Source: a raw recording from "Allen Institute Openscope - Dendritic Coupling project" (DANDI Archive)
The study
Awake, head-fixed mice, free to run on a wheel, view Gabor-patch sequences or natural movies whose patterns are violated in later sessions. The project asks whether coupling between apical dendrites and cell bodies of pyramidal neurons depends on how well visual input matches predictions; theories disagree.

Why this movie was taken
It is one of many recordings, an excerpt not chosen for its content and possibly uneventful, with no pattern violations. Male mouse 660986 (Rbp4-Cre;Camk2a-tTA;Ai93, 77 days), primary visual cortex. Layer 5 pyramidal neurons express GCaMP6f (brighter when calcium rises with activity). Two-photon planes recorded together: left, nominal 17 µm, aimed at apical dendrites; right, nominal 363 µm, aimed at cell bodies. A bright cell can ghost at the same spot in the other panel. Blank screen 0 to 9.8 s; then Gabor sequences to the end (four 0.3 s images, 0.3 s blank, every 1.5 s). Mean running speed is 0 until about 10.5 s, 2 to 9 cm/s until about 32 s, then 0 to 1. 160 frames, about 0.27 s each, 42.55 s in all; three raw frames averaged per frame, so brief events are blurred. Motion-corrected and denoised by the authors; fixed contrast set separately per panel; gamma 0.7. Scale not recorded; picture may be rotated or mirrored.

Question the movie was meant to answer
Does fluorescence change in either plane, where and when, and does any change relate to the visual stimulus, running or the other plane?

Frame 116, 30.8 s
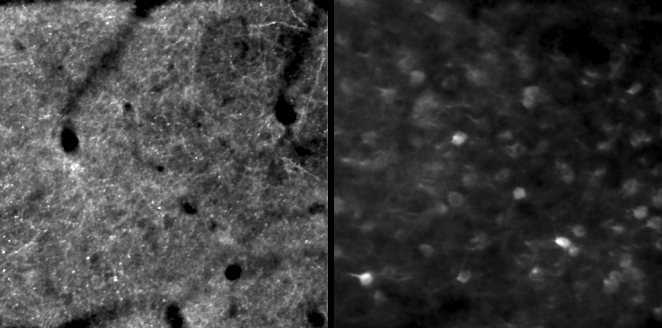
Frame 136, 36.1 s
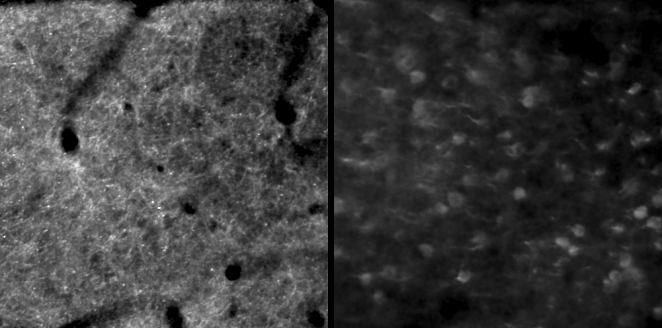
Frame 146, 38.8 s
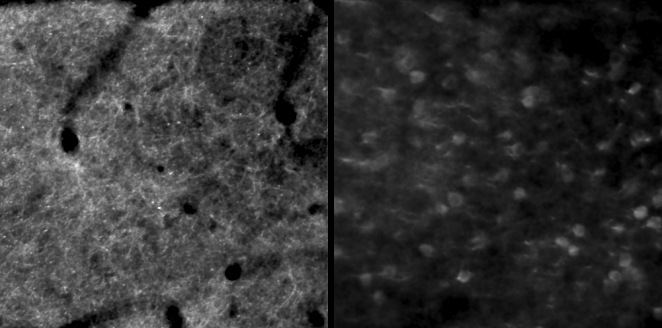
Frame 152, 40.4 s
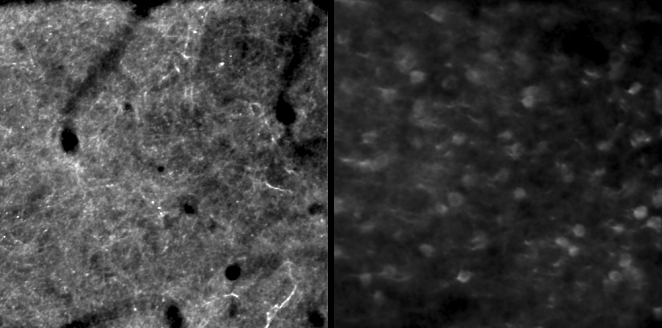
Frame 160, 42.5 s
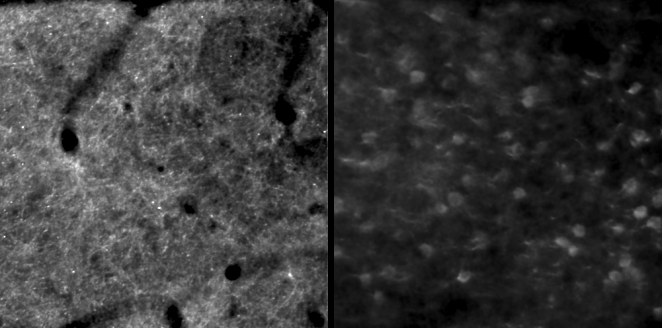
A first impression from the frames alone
The same dendritic spot lights alone twice and lies on a branch that lights along its length between those times. Seen: a compact spot brightens at 37.5 s and, as far as I can tell, at the same place again at 42.5 s, with most of the thin dendrite staying dim both times. At 40.4 s that dendrite lights as an extended segment. The notes treat these as separate events. Inference: one branch may switch between local calcium (branch point, spine cluster or local dendritic spike) and branch-wide calcium, at rest. Alternatives are a trunk crossing the plane, a second overlapping process, or three-frame averaging that hides spread.

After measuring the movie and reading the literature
Flashing spot probably not the lit branch's own
A small spot in the upper layer of mouse visual cortex flashes about seven times while a nearby dendrite stays dark, and hardly changes in the one event when that dendrite lights, so the two probably belong to different cell processes rather than to one branch switching modes.

Layer 5 apical tufts are crowded here, so a bright spot on a faint line need not belong to that line. The first reader saw a spot flash twice and its apparent host dendrite light in between, and inferred one branch switching between local and branch-wide calcium. The test that would settle cell identity, a z-stack, is missing, as are the unaveraged frames.

The spot is real. It is about 5 by 4 pixels, its centre repeats to a fraction of a pixel, it rises 0.25-0.35 against 0.004 noise, with negligible in-plane shift and no counterpart in the cell-body panel. The branch lighting at 40.4 s is real too.

The account needs correcting. The spot is active in seven events, not two, three of them during running. The branch is flat in 7 of 7. The branch has one event, and in it the spot takes little part: background-subtracted change is 0.00 to 0.04 depending on method, against 0.14-0.41 on the lit flanks. It is not strictly dark; its raw signal rises 0.07-0.09 with the surrounding haze, and a small bump starts one frame before the branch peak. The dim gap covers y 269-282, where the resting fibre is no dimmer than the next stretch that lights.

A thin line pointing at the spot brightens with it in 3 of 7 events, beyond random lines (0 of 120) and circular shifts (0 of 58), and not with the branch. In the other 4 events the line is undetected, at less than proportional scaling predicts, so the spot may mix sources or be independent of the line.

I therefore favour overlapping processes in projection: spot and lit branch are different neurites, about 70%. That the line is the spot's own cell is about 45%. Local events on the same dendrite remain possible (about 15%), as does one cell whose branch dips out of plane (about 10%). What is seen is the dissociation, seven events one way and one the other; cause and cell identity are inferred. Averaging and denoising could hide brief spread and alter small amplitudes, and the excerpt limits us to one branch event, but they are unlikely to create the repeated spot.

The literature makes this ordinary. In V1 layer 5 tufts, branches of one cell are highly correlated while another cell's branch in the same field is not, and a spine over a shaft can be misread as local activity (PMC6974354). The consortium's earlier data paper names dendrites vertically traversing the plane (PMC10192216). No paper for this dataset was found. Three other movies contain similar overlaps by a crude detector. Nothing new is established.

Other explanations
1. Same dendrite with truly local events at the spot (spine, spine cluster, local spike), the branch-wide event barely reaching that stretch. FOR: continuous resting fibre; weak spot rise of 0.00-0.04 at 152; 4 of 7 events with neither line nor branch. AGAINST: both flanks gain 0.14-0.41 while a stretch equally bright at rest gains 0.01-0.08. About 15%. 
2. A spine, bouton or small structure of another cell beside or above the branch, its line coactivity fortuitous. FOR: compact, four line-free events. AGAINST: three line-coincident events, 0 of 58 circular shifts match. It is a version of the main explanation as regards the branch, about 25% and included in its 70%. 
3. The lit branch dips out of the plane near the spot, same cell but not same depth. Fits the signal gap; not testable without a stack; about 10%. 
4. Crosstalk from the soma plane: excluded for the spot. 
5. Motion: in-plane shift at most 0.05 px. Axial motion not measured; unlikely for a single spot. 
6. Averaging, denoising or excerpting: three-frame averaging hides onset order and brief spread; the authors' denoiser could weaken or smear brief signals; the excerpt gives only one branch event and cuts the last spot event. These could alter amplitudes and perhaps the 151 bump, but are unlikely to make a repeated spot with a branch flat in 7 of 7 events. Under 5%.

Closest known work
Nearest: PMC6974354 (opened, passages). Awake mouse V1 layer 5 tufts: sibling branches of one neuron correlate at r = 0.92, a branch of another neuron in the same field behaves differently, branch-specific events are under 3%, single spines can be active without the dendrite, and spines above a shaft can be misread as local dendritic signals. Same: area, cell type, the ambiguity. Differs: z-stack reconstruction of each imaged neuron; here no stack. 
PMC6821494 (opened, passages): motor cortex; most dendritic transients coincide with global events, some are restricted to single spines. Differs: contiguous identified dendrite. 
PMC10192216 (opened, passages): earlier OpenScope dataset; one ROI may be spatially discontinuous, and many segments likely include 'dendrites vertically traversing the imaging planes'. 
PMC10860604 (opened, passages): same stimulus family; ROI statistics only. 
Left as new: nothing established; only this one example.

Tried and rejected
Soma partner: a cell at (70,52) is high at 141-142 (r = 0.45) but not at 112 or 160; a cell at (305,138) has r = -0.12. None assigned. 
Component-size null for the co-activity map went against it (shifted nulls reach 201 px, line component 155 px); line nulls were used instead. 
Displaced-line nulls in a check were partly invalid because some lie along the line; replaced in a check. 
The line was first seen in a map using all of frames 95-160, so the 95-144 map with frame 160 held out is only a partial hold-out, and one event. 
The composite co-active mask was only 1.5 MAD at frame 160. 
The vertical line (272,168)->(287,213) rises at 142 but not at 160 (0.003), so not claimed. 
My first claim that the spot stays dark with the branch was too strong; narrowed after a check. 
Gabor locking: seven events at scattered phases by hand calculation; too few to test.

